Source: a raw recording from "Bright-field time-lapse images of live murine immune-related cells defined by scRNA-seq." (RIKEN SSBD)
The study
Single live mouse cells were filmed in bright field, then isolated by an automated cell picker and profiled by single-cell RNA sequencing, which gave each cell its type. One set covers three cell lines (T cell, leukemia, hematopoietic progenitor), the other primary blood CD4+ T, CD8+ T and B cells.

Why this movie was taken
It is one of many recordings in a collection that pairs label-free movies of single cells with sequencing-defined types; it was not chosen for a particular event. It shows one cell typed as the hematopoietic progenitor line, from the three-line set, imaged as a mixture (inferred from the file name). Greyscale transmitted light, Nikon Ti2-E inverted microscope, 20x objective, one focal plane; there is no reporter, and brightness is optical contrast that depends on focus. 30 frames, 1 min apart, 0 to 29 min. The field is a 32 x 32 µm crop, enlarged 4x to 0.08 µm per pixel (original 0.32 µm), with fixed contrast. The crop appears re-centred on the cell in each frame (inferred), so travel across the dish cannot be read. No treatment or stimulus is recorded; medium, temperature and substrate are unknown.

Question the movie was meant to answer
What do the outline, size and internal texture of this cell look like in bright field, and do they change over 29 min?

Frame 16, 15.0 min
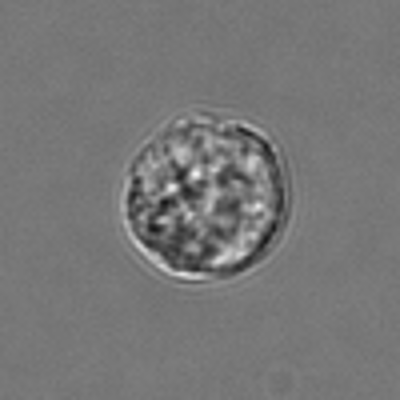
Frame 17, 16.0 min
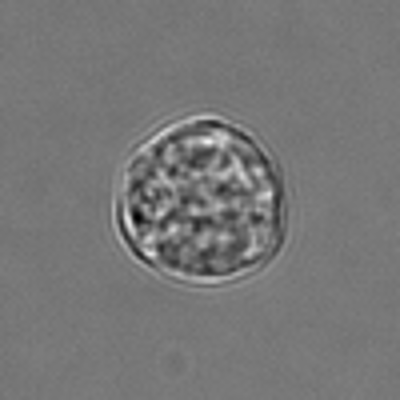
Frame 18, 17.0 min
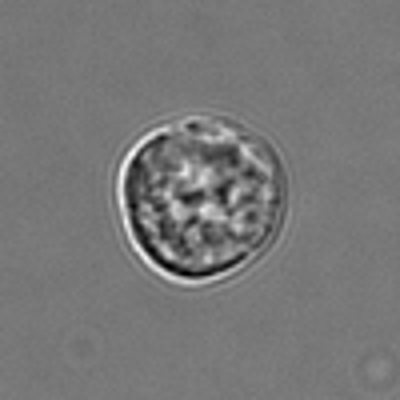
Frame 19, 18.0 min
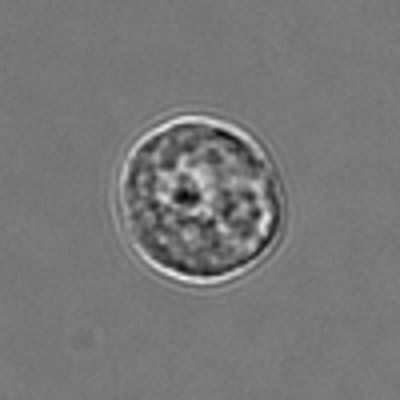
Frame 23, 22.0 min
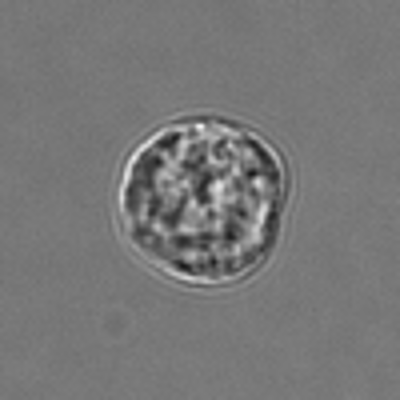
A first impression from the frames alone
A background spot may act as a landmark: the cell seems to travel until 17 min and then pause, just as its surface calms. Seen: a faint spot is visible in every frame from 15 to 22 min. Relative to the cell it shifts along a nearly straight path by about 8 µm (15–16 min) and 7 µm (16–17 min). It then stays within roughly 1–1.5 µm per minute to 22 min (rough readings from the contact sheets). The pause covers the clear texture match at 17–18 min and the calm outline at 18–21 min. Inference: if the spot is fixed to the dish or optics, the re-centred crop turns it into a record of cell displacement, which the notes held to be unreadable. Established geometry: a cell about 13.5 µm wide rolling without slip over 7–8 µm would turn by roughly 60–70°, enough to replace the focal-plane texture and reshape the apparent outline. Much of the earlier restlessness could then be rolling of an uneven cell, and the calm a stop. Against this: a brighter second spot at 17 min is not seen at 18 min, so some objects may float, and identity of the spot across 15–17 min is assumed.

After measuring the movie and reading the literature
Background reveals a cell's hidden stop-and-go travel
Faint background marks in a movie centred on one mouse blood progenitor cell show that the cell shifted about 136 µm in one general direction, in bursts filling 11 of 29 minutes, and was nearly still for the other 18; why it moved is unknown, and stopping did not reliably calm its surface or interior.

Two tests this claim needs could not be run: reading the uncropped field, and measuring rotation or flow. The cause of the motion is therefore untested, and the link between stopping and calm came out weak.

What is seen is solid. A faint spot is present in 8 of 8 frames from 15 to 22 min, shifting 8.8 and 7.5 µm against the crop and then 0.6 to 1.4 µm per minute. The background mottle, measured with the spot masked out, gives the same steps in 7 of 7 intervals (0.30 µm rms, worst 0.62) and explains why the spot is missing at 14 and 23 min. Wrong frame pairs pass the same test in 2 of 90 cases, and two-step sums close in 25 of 25 triplets.

The mottle covers all 29 intervals. The cell travels in 11 minutes, net +130,+41 µm, and is nearly still in 18, net below 1 µm. There are four pauses; the one at 17 min is not special.

The depositors' re-centred crop creates the apparent motion of the spot: that is the point of the finding. Re-centring on a changing outline adds little, since cell position within the crop was corrected. It could not create bursts of 4 to 24 µm. Dish drift under the camera could, if the mottle belongs to the optics. In one other movie, dish debris follows the mottle within one pixel in 8 of 8 minutes while the cell passes it; for the main movie this is inferred.

Three of 5 other cells also travel, all progenitor-line; a T cell and a leukaemia cell do not. Fast steps in the four moving movies lie in one quadrant in 61 of 61 minutes. With round shape this favours passive carriage and sticking (about 65%, inferred) over active migration (about 20%), though stage drift would share the direction and a possibly still neighbour cell speaks against uniform flow.

The calm at 17-22 min is real but does not generalise. The 1-4 min pause is more restless (0.120) than travel (0.098). Fast and slow minutes differ at p=0.023, but p=0.16 without that one pause, and 0.11 by circular shift. No other movie shows the outline link. Texture in pauses matches only 0.30 to 0.39, where a simulated still sphere keeps 1.0 and one turned by 60 degrees 0.43. Noise, focus or internal change must contribute, so rolling is not needed for most texture change, though it may occur in bursts.

Uneven rolling of blood-lineage cells is known from HL-60 under flow (PMC5349612), and background alignment from PMC11355451. The record reports none of this. What remains new is modest: these crops keep a readable record of travel.

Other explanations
1. Floating spot, or different spots in different frames: under 3%. Mottle measured without the spot gives the same steps in 7 of 7 intervals.
2. Stage or plate drift with a camera-fixed pattern: about 10% for the main movie. The deciding test, matching background between plates, found no overlap, and sub-pixel residuals did not separate camera from dish. A shared direction in 61 of 61 minutes would also suit drift. Against: debris in plate11_39 stays with the mottle in 8 of 8 minutes; two movies show no drift.
3. Active migration in bursts: about 20%. For: 4 of 4 progenitor cells moved and 0 of 2 others; the possible still neighbour; immune cells above 10 µm/min are mentioned in the abstract of PMC11520405 (not opened). Against: round outline, no lasting front, one shared quadrant on four plates.
4. Rolling explains the restlessness and stopping explains the calm: about 10%. For: rho 0.42 (outline) and -0.43 (texture) in the main movie, and a texture link in plate11_39 (rho -0.43). Against: circular-shift p 0.11 and 0.07; a simulated rigid sphere keeps a texture match of 1.0 when still, 0.56 after 40 degrees and 0.43 after 60 degrees, yet the real cell scores only 0.30-0.39 on average in its four pauses, so most texture change happens without travel. The simulation has no noise, focus shift or deformation, so it does not exclude rolling during bursts. A near-still T cell also shows a speed-texture link (rho -0.57).
5. Sliding or brief detachment: cannot be told from rolling at 1 frame per min.

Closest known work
PMC5349612 (opened by passages), nearest for the biology: HL-60 leukaemia cells rolling on P-selectin, with rotation and translation tracked separately by dark field at 30 frames/s; adhesion is patchy and transient detachment breaks the link between travel and rotation. Same: uneven progress of a round blood-lineage cell, followed without labels. Differs: imposed flow, known ligand, rotation measured.
PMC11355451 (opened by passages), nearest for the method: fiducial-free alignment of time-lapse frames from image content, to remove stage drift. Same: background as reference. Differs: it does not recover travel from cell-centred crops.
PMC11809811 (opened by passages): tracking of highly motile T cells; no background landmark in the passages read.
PMC8655078 (not opened): bright-field drift correction for super-resolution. PMC11520405 (not opened): immune-cell speeds above 10 µm/min.
What is left as new: only that these deposited cell-centred crops keep a readable record of travel, and its values for these cells.

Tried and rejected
Gain-3 view saturated. Debris step 10-11 min in plate11_39 dropped because the object was only entering the crop (match 0.54). First registration of 5-6 min was spurious (peak 3.4 against 3.3) and was replaced by (-15.7,-7.4) µm. Background match between plates found no clear overlap. Sub-pixel residuals were inconclusive. Background near the plate11_39 neighbour cell did not register every minute in a check. In the earlier draft the debris agreement was worded incorrectly; it is exact in 5 of 8 minutes and within one pixel per axis in all 8. Correlations in a check for the main movie included the spurious step; those in a check use the corrected one. No direct measurement of rotation was possible.

